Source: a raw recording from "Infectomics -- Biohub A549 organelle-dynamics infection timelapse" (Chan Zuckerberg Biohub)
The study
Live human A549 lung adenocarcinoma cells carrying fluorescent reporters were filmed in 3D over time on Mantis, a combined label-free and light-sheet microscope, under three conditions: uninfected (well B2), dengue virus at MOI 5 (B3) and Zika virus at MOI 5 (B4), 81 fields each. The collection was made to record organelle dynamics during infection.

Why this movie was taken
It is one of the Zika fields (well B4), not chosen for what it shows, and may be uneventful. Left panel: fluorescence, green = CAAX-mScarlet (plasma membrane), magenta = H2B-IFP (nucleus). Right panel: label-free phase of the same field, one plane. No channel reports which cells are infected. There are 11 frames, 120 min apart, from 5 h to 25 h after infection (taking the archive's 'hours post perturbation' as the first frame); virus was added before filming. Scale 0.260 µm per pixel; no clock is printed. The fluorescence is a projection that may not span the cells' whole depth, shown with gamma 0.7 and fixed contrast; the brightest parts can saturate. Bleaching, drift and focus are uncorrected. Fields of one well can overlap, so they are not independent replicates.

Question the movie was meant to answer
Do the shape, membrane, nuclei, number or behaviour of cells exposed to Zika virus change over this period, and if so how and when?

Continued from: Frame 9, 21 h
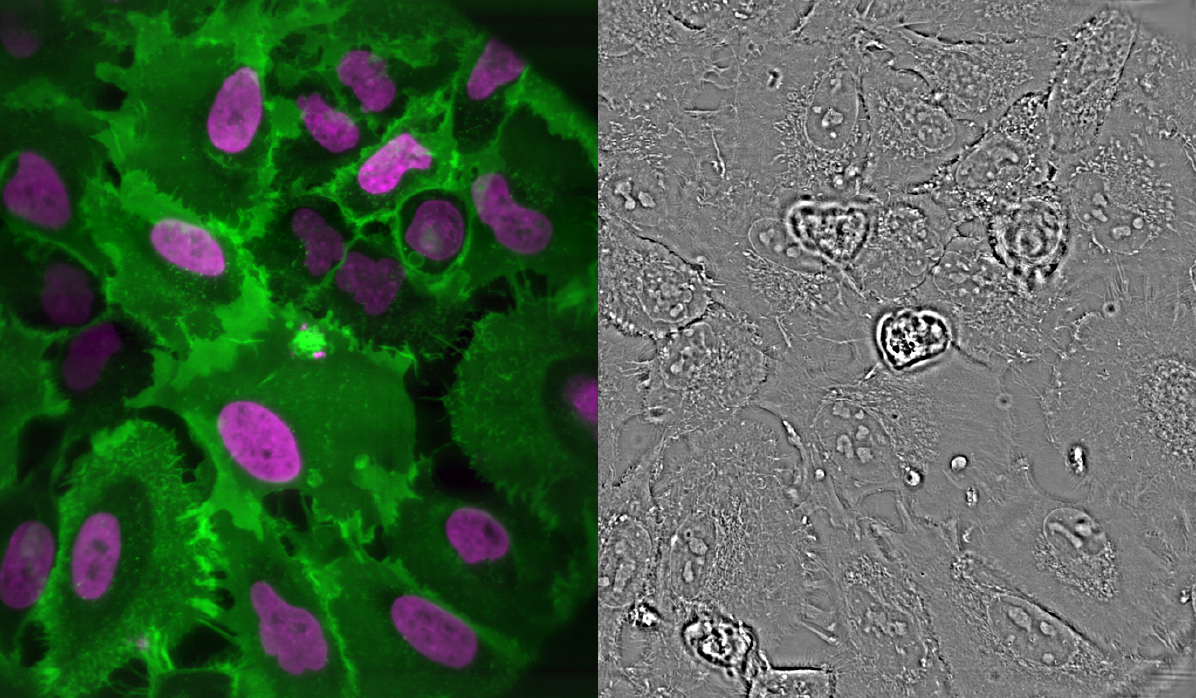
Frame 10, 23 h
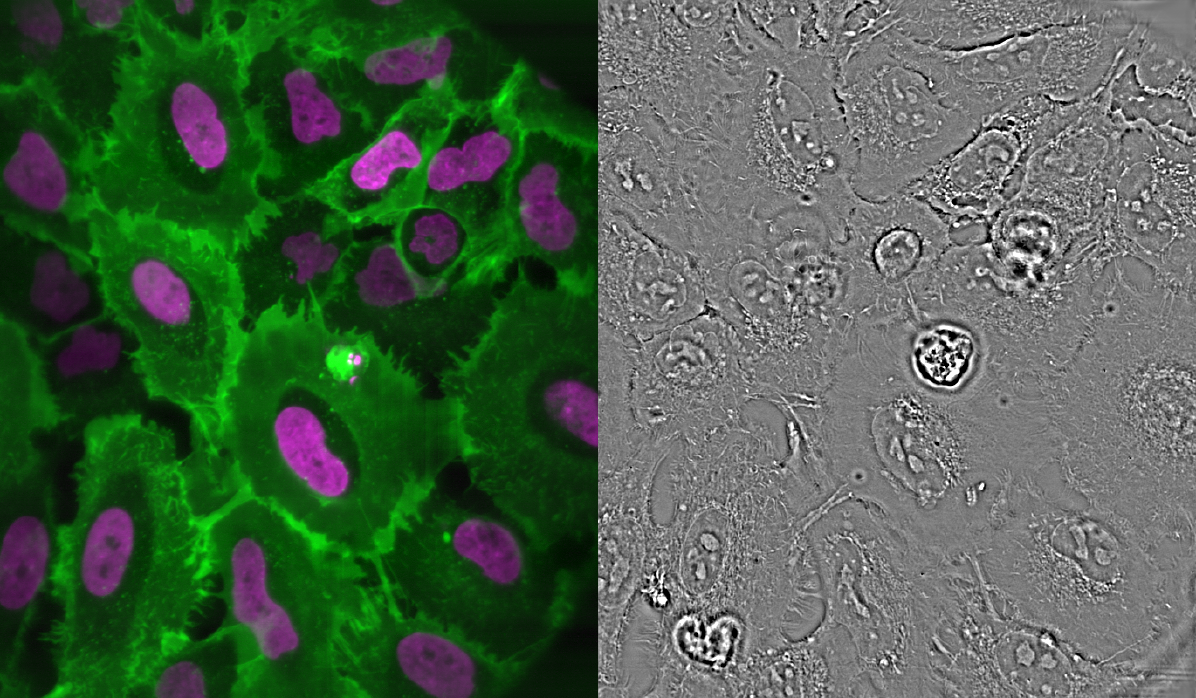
The rounded cell stays pressed among its neighbours, and whether it lies inside one of them is unresolved. The dim daughter nucleus next door now bends around its membrane ring with a thin tail beneath it, as host nuclei do in entosis. But the ring has been there since 5 h, whereas this daughter's mother came up beside it only at about 15–17 h, so it cannot have been the host from the start; simple pressure from a stiff, rounded neighbour would also bend a nucleus. The rounded cell's own nucleus has shrunk and become lobed again, and refractile bodies have appeared in phase; decline is possible, but this nucleus has changed shape repeatedly without breaking up.

The other dim daughter has a smaller, star-shaped nucleus with a sharp rim in phase. Similar changes at 13 and 17 h reversed, so I would not call it death.

The central cell's corpse is a refractile sphere with dense H2B beads over its partner's lamella. The lower-edge corpse is likewise a compact refractile body at the margin of the large ruffled cell. The upper cluster has lost most of its refractility and lies as darker granules beside a living nucleus.

No new death is clear, and most cells remain spread, with normal nucleoli.

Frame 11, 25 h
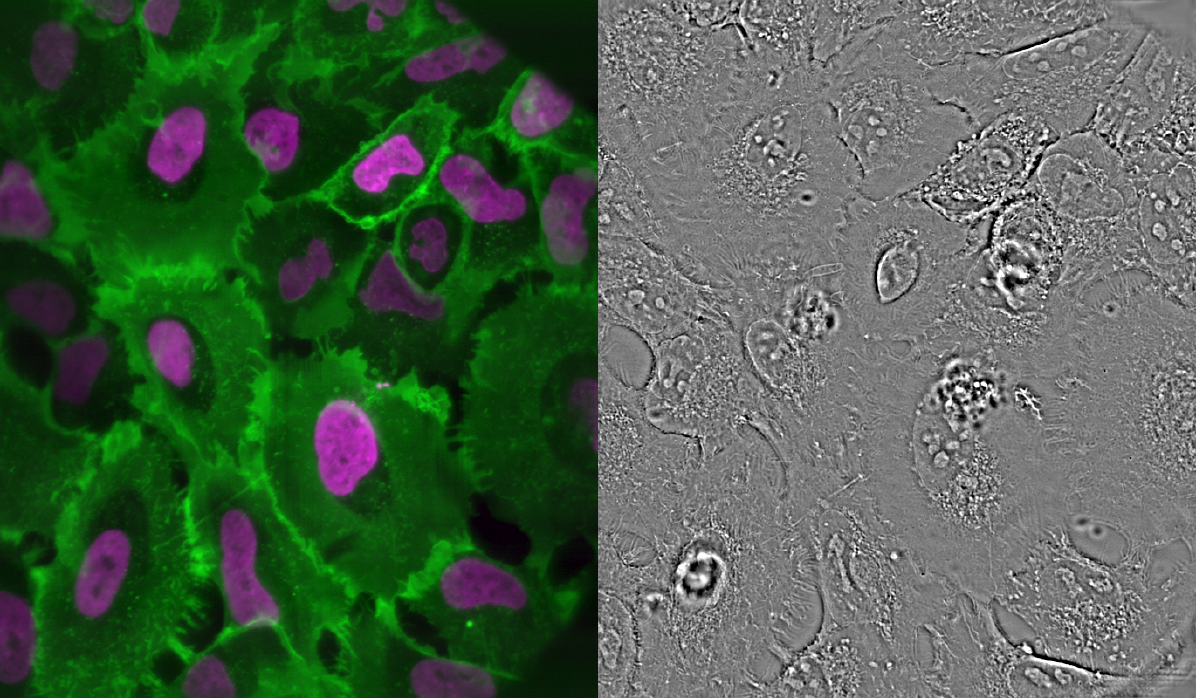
The central cell's corpse is breaking up. Its compact sphere has become loose refractile granules beside the partner's nucleus, leaving two small H2B beads and a patch of folded membrane. The partner may be engulfing and digesting it, as epithelial cells can do, or it may have lysed and scattered. The lower-edge corpse has shrunk to a thick-rimmed ring directly over the nucleus of the large ruffled cell, so it has either been taken up or come to rest on top. The upper cluster remains as dark granules beside a living nucleus.

The rounded cell keeps its membrane ring, and the neighbour's nucleus is now pressed into a concave wedge around it. That shows close squeezing, and late enclosure by this neighbour is possible, but no host membrane distinct from the cell's own can be made out. Its nucleus is more deeply lobed but unfragmented. The star-shaped daughter nucleus is now smoother and two-lobed, still sharply rimmed in phase, while its cell remains spread.

By 25 h, living cells leave only a few percent of the field open, and divisions continued alongside a few deaths. No widespread cytopathic change is visible; without an infection marker, none of these events can be assigned to Zika.

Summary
This loose A549 sheet renews and rearranges itself through crawling, division, death and possible corpse clearance. Throughout, cells spread lamellae and withdrew along retraction fibres, probably by actin-driven protrusion and adhesion turnover; cell-free area fell from roughly 18% at 5 h to 5% at 15 h and 3% at 25 h. Two daughters were finishing mitosis at 5 h. A cell with mottled chromatin at 11 h had become two daughters by 13 h. Their connecting strand and central bead, probably a midbody, were visible at 15 h and gone by 17 h, when both nuclei looked like interphase nuclei. Three more divisions are inferred between 19 and 21 h from paired nuclei. A lower-edge cell was blebbing by 15 h, lost its visible nucleus by 17 h and held H2B fragments at 19 h. The central cell's nucleus changed reversibly at 13 h, but by 19 h the cell had blebbed and its chromatin fragmented, probably by apoptosis. A second cell beside it blebbed with a compact nucleus and probably died. The remains condensed by 21 h; at 25 h the central cell's were loose granules beside its partner's nucleus. One rounded cell persisted from 5 to 25 h, pressed among or possibly inside neighbours.

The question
Partly. The movie shows how these virus-exposed cells changed, but not whether Zika caused it. Shape and membrane ruffles changed continually with migration. Nuclei mostly kept smooth outlines and nucleoli; the apparent shrinkage at 13 and 17 h reversed and partly reflects nuclei leaving the projection. Division occurred at 11–13 h and probably at 19–21 h. One clear and two probable deaths appeared between 15 and 19 h. No widespread rounding or vacuolation appeared by 25 h. Three uninfected fields also crawled, divided and closed gaps, and contained sharply rimmed nuclei and ringed, rounded cells; none showed a clearly fragmenting cell like the central one, though one edge cluster of bubbles was ambiguous. Two other Zika fields each contained blebbing deaths. That hints at more death with virus, but the fields are too few and may overlap within a well. Cells crossed the field edges, infection is unmarked and two-hour gaps hide fast events. In other work the impedance of Zika-infected A549 cells began to fall only around 24 h (PMC9431523), so filming may stop too early.

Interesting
1. A persistent rounded cell: it kept an unfragmented nucleus for 20 h, while the adjacent nucleus bent around it at 23–25 h. A crescent-shaped outer nucleus is a feature of entosis (PMC7563411), but the membrane ring was present at 5 h, before that neighbour arrived, and uninfected rounded cells show similar rings. Low confidence in entosis; full 3D stacks, a host-vacuole marker such as LAMP1, and ROCK inhibition would test it.

2. Reversible nuclear change: the central nucleus became narrower and sharply rimmed at 13 h with about a third of its H2B signal, recovered fully by 15 h, then its cell died by 19 h. Full recovery argues that the nucleus deformed and lifted rather than lost chromatin. The left cell did much the same at 17 h and then apparently divided, so a link to death is a guess. Nuclear volume, a caspase reporter and faster imaging in infected and uninfected wells would help.

3. Epithelial corpse clearance: the partner spread towards or under the central corpse, whose granules lay beside its nucleus at 25 h, and the lower-edge corpse came to lie over another cell's nucleus. Neighbours may have engulfed them, limiting or spreading viral material. Low to moderate confidence; 3D membrane imaging, a pH-sensitive corpse label and viral antigen staining would distinguish uptake from debris lying on top.

